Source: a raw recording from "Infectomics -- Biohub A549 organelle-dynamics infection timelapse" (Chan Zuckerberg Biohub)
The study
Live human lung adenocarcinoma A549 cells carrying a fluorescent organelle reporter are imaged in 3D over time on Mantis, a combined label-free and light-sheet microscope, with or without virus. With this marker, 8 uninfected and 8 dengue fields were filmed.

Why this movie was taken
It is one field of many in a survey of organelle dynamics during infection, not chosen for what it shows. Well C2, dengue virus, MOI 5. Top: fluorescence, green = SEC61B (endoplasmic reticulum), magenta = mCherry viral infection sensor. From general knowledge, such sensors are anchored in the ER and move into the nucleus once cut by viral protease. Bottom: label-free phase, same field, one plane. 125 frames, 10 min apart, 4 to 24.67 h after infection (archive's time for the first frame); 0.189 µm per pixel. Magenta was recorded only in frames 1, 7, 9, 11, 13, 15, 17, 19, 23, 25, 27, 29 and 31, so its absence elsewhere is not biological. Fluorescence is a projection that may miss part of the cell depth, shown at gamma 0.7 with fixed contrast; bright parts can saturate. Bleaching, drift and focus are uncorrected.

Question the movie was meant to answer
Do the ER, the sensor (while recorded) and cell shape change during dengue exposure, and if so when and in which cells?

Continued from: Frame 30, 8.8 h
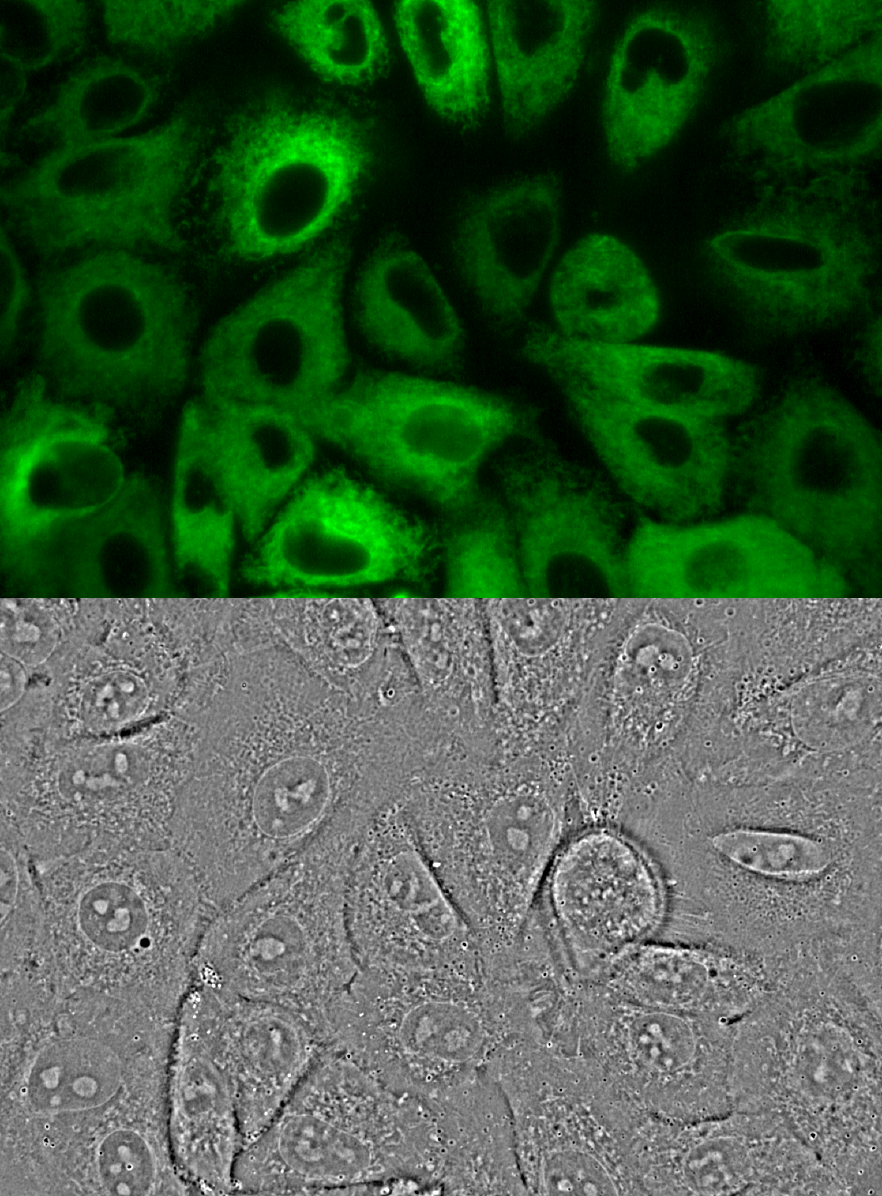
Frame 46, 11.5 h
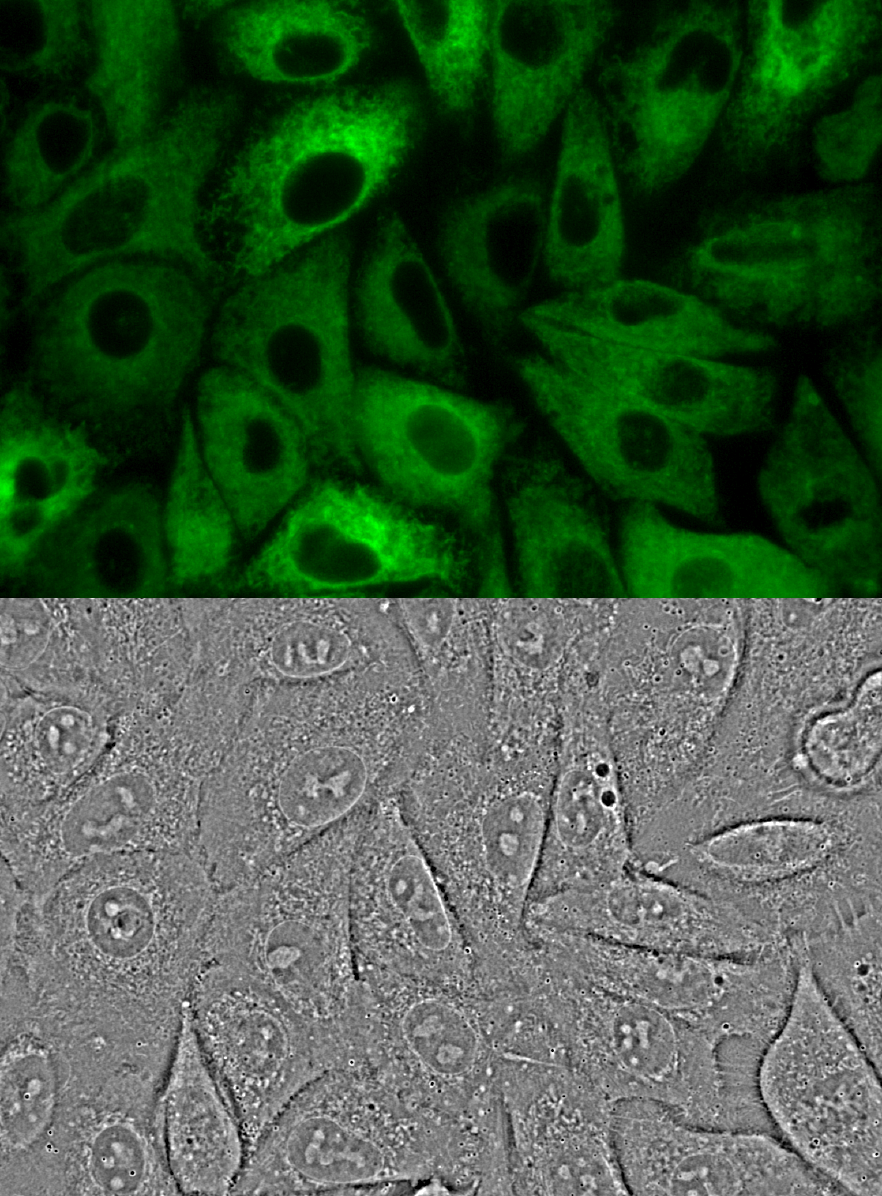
At 9.0 h, the last sensor recording, nuclear sensor exceeds that of the surrounding cytoplasm in about 60% of measurable nuclei, against none in the uninfected fields. Viral protease is therefore probably active in most cells, while the round left-hand cell and the lens-shaped cell still have sensor-poor nuclei. The ER meshwork persists in most cells.

The triangular cell completes division, giving two ER-wrapped daughters by 9.3 h. Their small SEC61B-poor centres enlarge into nuclei by 10.2 h, fitting renewed nuclear import and envelope growth. The upper daughter elongates; the lower flattens beside the earlier pair. Two dark phase bodies persist beside the upper daughter's nucleus, with small SEC61B gaps nearby, so they are probably vacuoles or lipid droplets, not specific signs of infection.

Division continues at the right. A cell at the edge retracts at 11.2 h, is round at 11.3 h and waisted by 11.5 h, probably in cytokinesis. The large cell at lower right retracts after 11.2 h, leaving fibres to its old footprint, and its broad nuclear area gives way to an irregular ER-poor patch, probably mitotic entry.

At far left, ER partly covers one side of a nucleus and then indents it by 11.5 h, through infolding or overlap.

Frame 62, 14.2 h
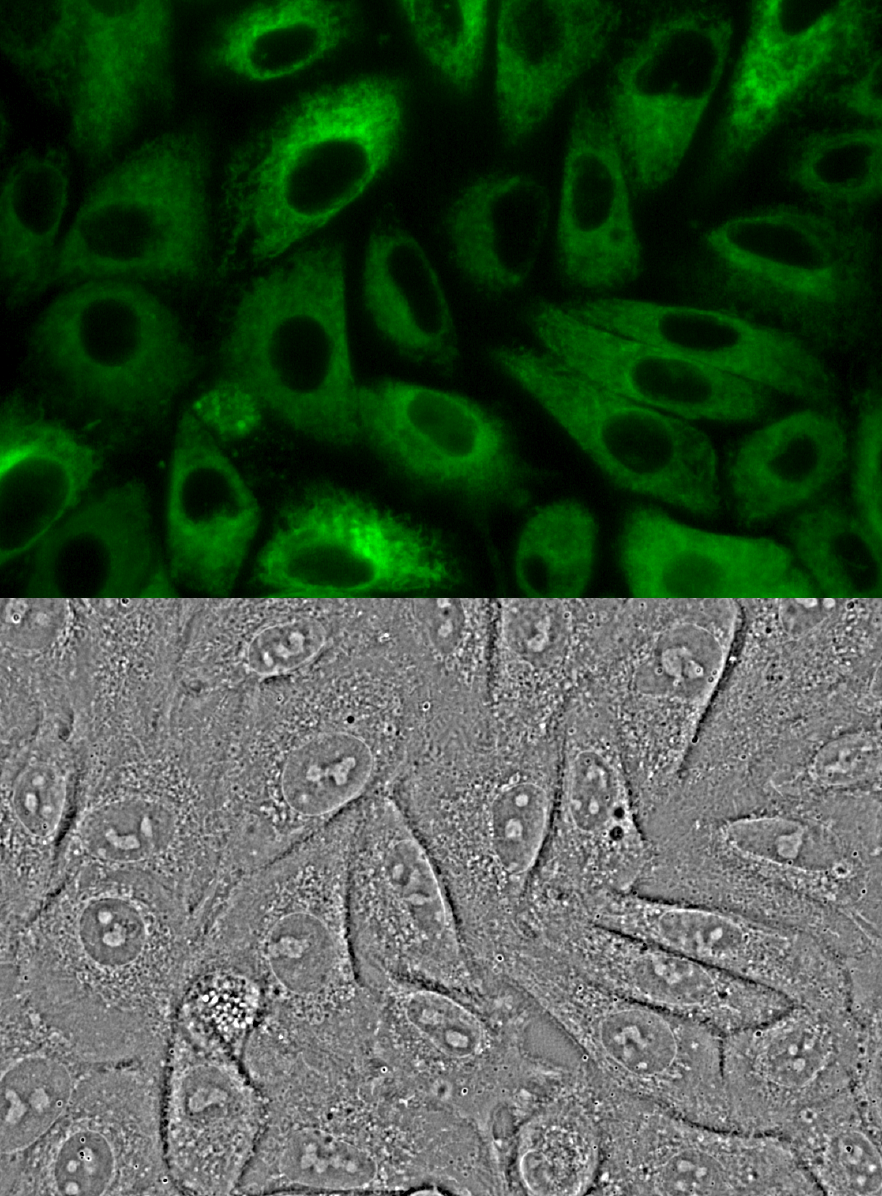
One cell at lower left, beside the tailed cell, dies abruptly, the first clear death in this field. At 12.0 h its ER still rings an intact nucleus; by 12.2 h both are gone, leaving bright SEC61B globules, phase-dense granules and a smooth balloon-like bleb. The fragments later compact beside the tailed cell's tip. Such rapid fragmentation suggests apoptosis, in which caspases dismantle the cytoskeleton and nucleus, possibly with later membrane rupture. Its nucleus was among the most sensor-rich at 9.0 h, so it was probably infected and dengue is a plausible trigger, though its ER gave little warning.

Two divisions finish meanwhile. The large lower-right cell is round at 11.7 h, forms two bodies by 11.8 h, and ER wraps both daughters' small nuclei as they flatten by 12.3 h. The waisted right-edge body gives a spread daughter whose nucleus re-forms from 12.0 h.

A cell at the lower edge is round by 12.8 h and blebs at 13.3 h. By 13.8 h ER outlines two small dark areas, and by 14.2 h one, probably a lobed nucleus re-forming after mitosis; a sister may lie beyond the edge.

The far-left nucleus is again a single oval. Most survivors keep their perinuclear ER and nucleoli.

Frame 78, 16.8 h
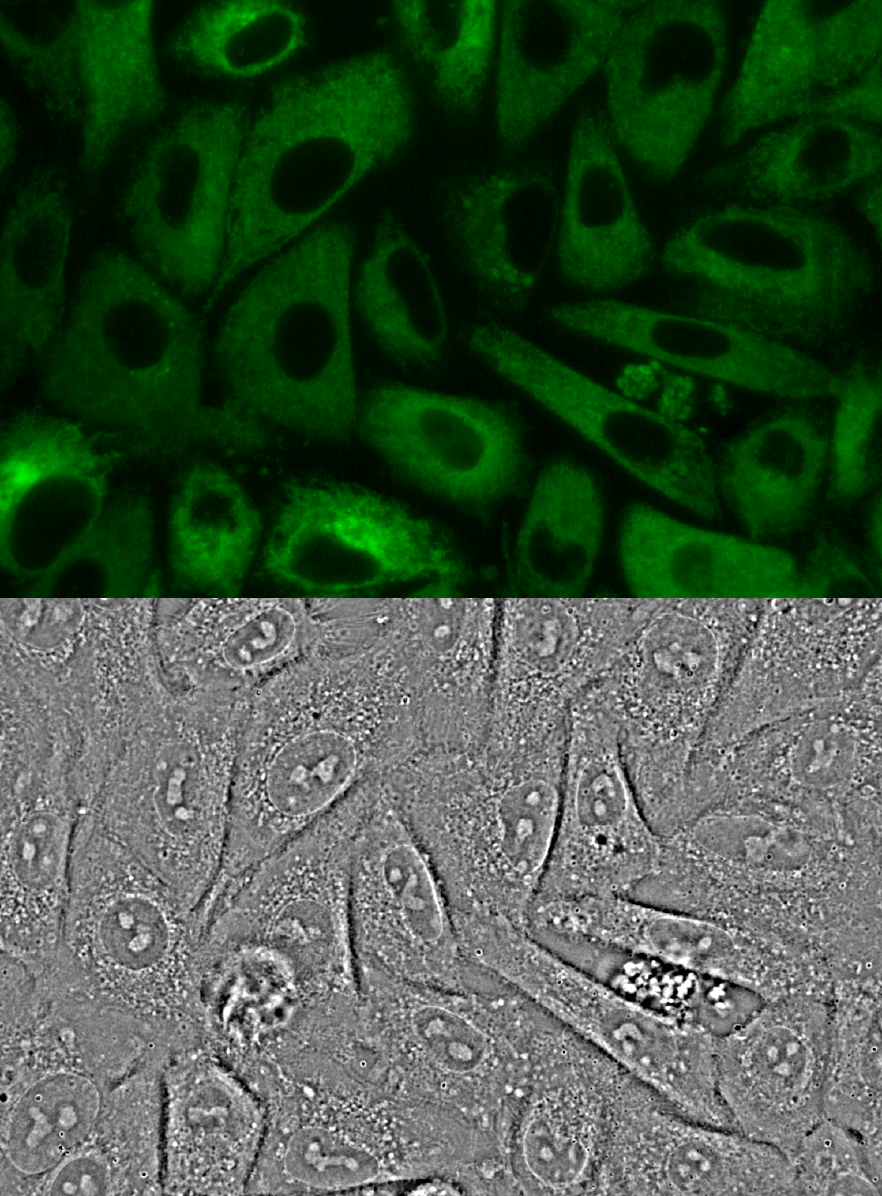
A second cell dies, again abruptly: the middle of the three stacked cells right of centre, probably the upper daughter of the first division seen there. Its ER still rings an intact nucleus at 16.0 h. By 16.2 h it has broken into SEC61B globules and phase-dense granules, which form separate clusters by 16.8 h. This resembles the first death and again suggests apoptosis. Its nucleus had the strongest sensor signal measured at 9.0 h, so infection is likely and could be responsible, but its ER gave no clear warning.

The first corpse loses nearly all its SEC61B signal by 16.8 h, while its phase-dense remnant persists, probably through membrane rupture and proteolysis.

The round lower-edge cell flattens from 14.7 h and regains one large nucleus with nucleoli, fitting post-mitotic respreading. After 16.3 h the tailed cell withdraws its tip; its ER becomes mottled and its nuclear area shrinks, so early mitosis or early death is possible.

The large upper cell, one of those with raised nuclear sensor, loses about a third of its brightest perinuclear ER signal between 14.7 and 15.5 h, with its nucleus intact. The rest of the field holds its level, so ER redistribution or turnover fits better than bleaching or focus.

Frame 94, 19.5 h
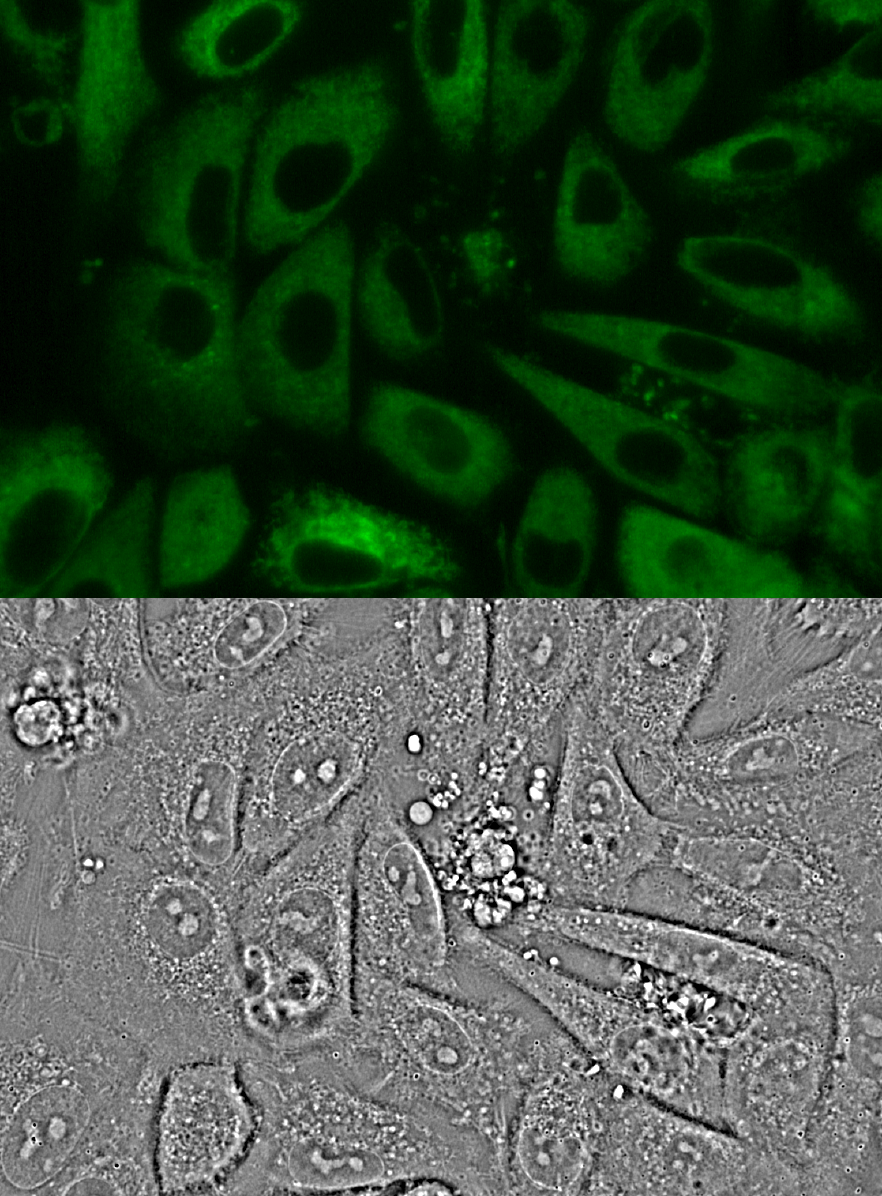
Cell death is now spreading through the field. A third cell, between the triangular cell and the stacked cells, keeps its nucleus through 17.7 h. By 18.2 h it has become a cluster of blebs, which then scatters smaller bodies, again suggesting apoptosis. It is the small cell whose nucleus was the most sensor-rich at 4 to 5 h and brightened further by 9.0 h, so it was probably infected. Its SEC61B was already dim and punctate at 16.8 h, perhaps an early sign of ER stress or simply low expression. Between 19.0 and 19.5 h the far-left cell probably dies too: its nucleus disappears, fine fibres remain over the vacated area, and a new blebbed corpse lies just above. The second corpse's SEC61B globules disperse and dim.

The tailed cell stays compact for hours and its ER-free nuclear area disappears by 19.5 h, without division or fragmentation. Normal mitosis is therefore less likely; contraction that piles ER over the nucleus, or early death, could explain it.

Two surviving right-hand cells narrow, and the lower-left cell loses its bright perinuclear ER. Dengue injury could link these changes, but uninfected fields also lose an occasional cell and dim by this age, so no single death or loss of brightness proves it.

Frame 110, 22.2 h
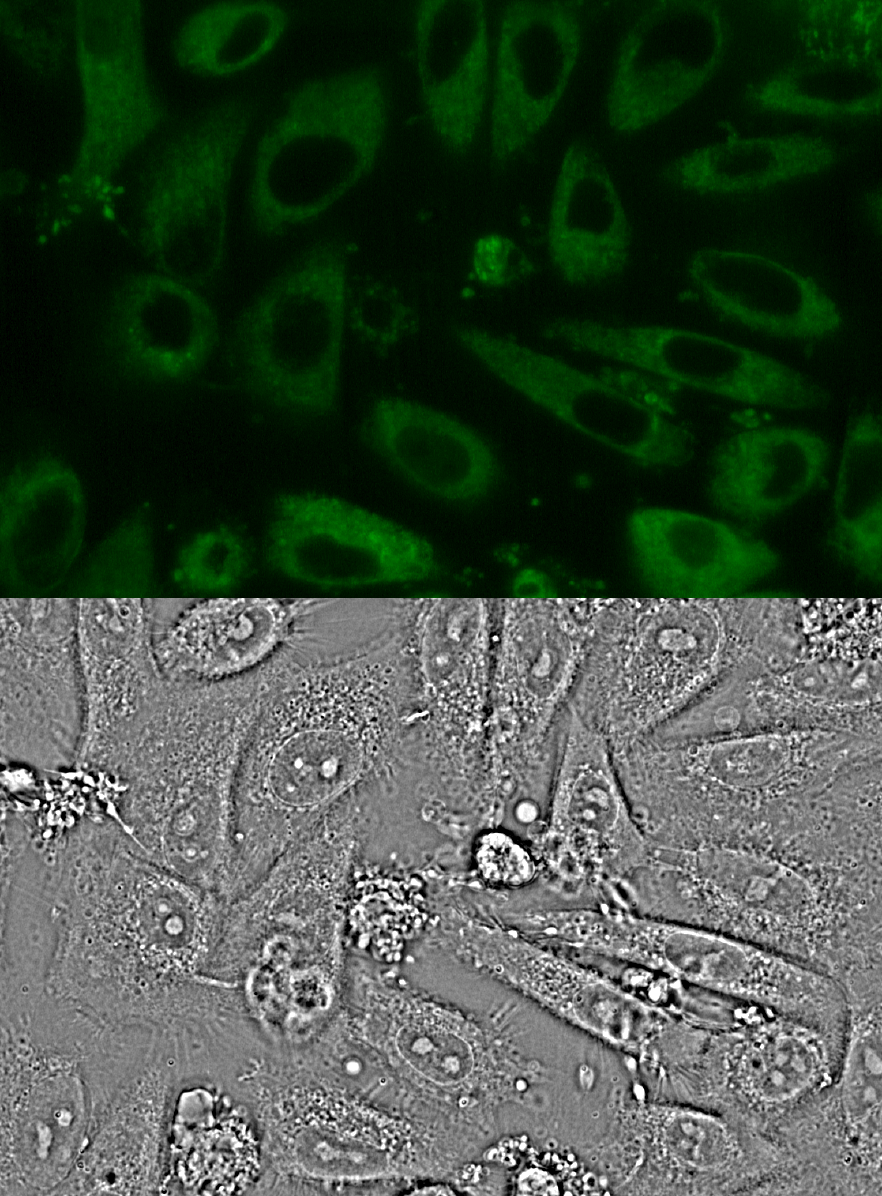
Death now accelerates: four more cells die, three of them nearly together. A cell at the upper-right corner becomes a granular cluster with bright SEC61B by 19.8 h. The tailed cell collapses into blebs and phase-dense granules by 21.0 h, a lower-edge cell by 21.2 h, and the narrow cell beside the triangular-shaped left-hand cell rounds at 21.2 h and blebs at 21.3 h. The last two still had ER-ringed nuclei at 20.8 h, again suggesting a rapid apoptotic switch, whereas the tailed cell's long contraction now looks like a prelude to death.

The narrow cell, like the third casualty, had a strongly sensor-filled nucleus at 9.0 h and dim SEC61B beforehand. Dim cells also survive, so low SEC61B does not predict death, and several sensor-filled cells are still alive.

The brightest lower cell loses about a quarter of its brightest perinuclear ER signal between 20.3 and 20.8 h, yet keeps its nucleus and shape. ER redistribution or stress could explain this; gradual field-wide dimming is probably largely bleaching, since uninfected fields dim too. Clustered deaths fit accumulating viral injury or harm spreading from dying neighbours, and these are not separated here. Most survivors keep nucleoli.

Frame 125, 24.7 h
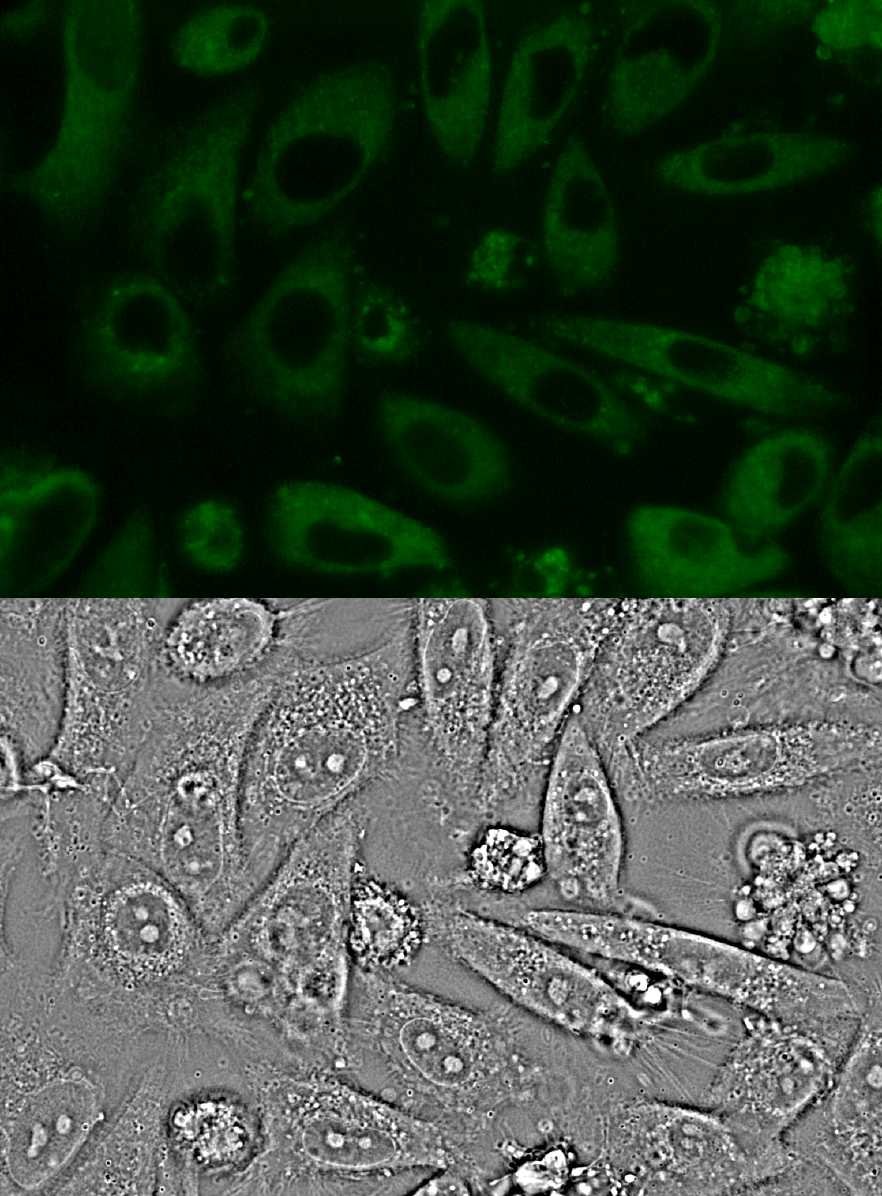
Death reaches the right-hand cell below the surviving spindle-shaped one, and this time its order is visible. The cell is still spread, with an ER-ringed nucleus, at 24.2 h. By 24.3 h it has rounded and blebbed, leaving retraction fibres around a preserved ER-free nuclear area that still holds nucleoli; by 24.7 h that area is lost in a cluster of blebs. Contraction before nuclear loss fits apoptosis, where caspase-activated actomyosin drives blebbing. Its brighter SEC61B probably reflects ER compaction. The thin upper-right cell also vanishes after 24.3 h as a blebbed mass appears beside the corner corpse, so it probably died too.

The far-left corpse loses its SEC61B globules, probably through rupture or detachment. Several survivors narrow, and the lower elongated cell trails retraction fibres, fitting weakened adhesion or stress.

Most survivors retain perinuclear ER and nucleoli to the end, and many of those nucleoli are now compact and round. Shape change and death are therefore clearer than any dengue-type ER remodelling. The nuclear sensor at 9.0 h makes earlier viral protease activity likely across the field, but its state in each dying cell was not recorded.

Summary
Dengue makes its polyprotein on the ER, so infection could alter ER form, release the sensor and stress or kill cells. From 4 h these A549 cells divided normally: several rounded, lost their nuclear envelope and rewrapped new nuclei in ER, most clearly at 6.0–6.7, 8.3–9.3 and 11.3–12.3 h. Meanwhile the sensor moved into nuclei. The median nucleus-to-cytoplasm ratio rose from 0.5 at 4–5.7 h to 0.7 at 7.0 h and 1.2 at 9.0 h, in daughters and in cells that did not divide, while puncta stayed cytoplasmic. The last probable division ended near 14.7 h.

The first clear death came at 12.2 h and the second at 16.2 h, then deaths accelerated to about ten by 24.7 h, some probable. Most dying cells kept an ER-ringed nucleus until shortly before they blebbed and broke into granules, which suggests apoptosis. Survivors narrowed, and their ER lost brightness and its ragged peripheral network. Most still kept an intact nucleus at 24.7 h.

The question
The sensor answers most clearly. Its nuclear entry begins at about 6–7 h and reaches about 60% of nuclei by 9.0 h, whereas nuclei in four uninfected fields stay near 0.5 to 24.7 h. Viral protease activity is the likely cause; a published ER-anchored dengue sensor, in other cells, enters nuclei from about 8 h [PMC9640912]. In a second field of this well, recorded throughout, 15 of 16 nuclei are sensor-rich by 13.8 h. Some cells lag, such as the lens-shaped one. Cell shape changes later: spread, touching cells (4.0–8.8 h) give way to narrowed, separated cells and corpses (16.8–24.7 h). Four early casualties whose nuclei could be measured at 9.0 h were all sensor-rich, but so are many survivors. The uninfected fields lose roughly one to four cells each and keep dividing past 19 h, so dengue probably adds to death and may stop division; one plate cannot prove it. The ER changes locally during mitosis and death, and some cells lose bright perinuclear network within an hour. Overall dimming is largely bleaching: SEC61B falls to about 20% here and 30% in two uninfected fields.

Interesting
1. Nucleoli, irregular and lobed through 16.8 h, are mostly one or two compact, round bodies in survivors at 24.7 h. In one uninfected field most stay lobed to the end, though another has round ones. This could mean reduced ribosomal RNA synthesis from infection or stress. I am moderately sure of the shape change, unsure of cause. Test with EU labelling, fibrillarin and UBF staining and viral antigen.

2. Daughters of the 6.7 h division carry two to three times their mother's earlier nuclear sensor by 8.0 h and fill before most neighbours. Uninfected daughters do not, so division alone is not enough. Envelope breakdown might help freed sensor or protease reach new places, or this mother was simply infected early. I am confident of the gain, unsure of the mechanism. Test with a cleavage-resistant sensor, protease inhibitor and more infected divisions.

3. Sensor entry precedes death by hours and varies between cells: the first casualty had a sensor-rich nucleus three hours before it died, yet others survive sensor-filled to 24.7 h. Survival may depend on viral load or on stress responses. I am fairly sure of the order, unsure of the link. Test by recording the sensor throughout with a caspase reporter and NS3 staining. Crowded phase granules at 24.7 h occur in uninfected fields too, so they are not a sign of infection.

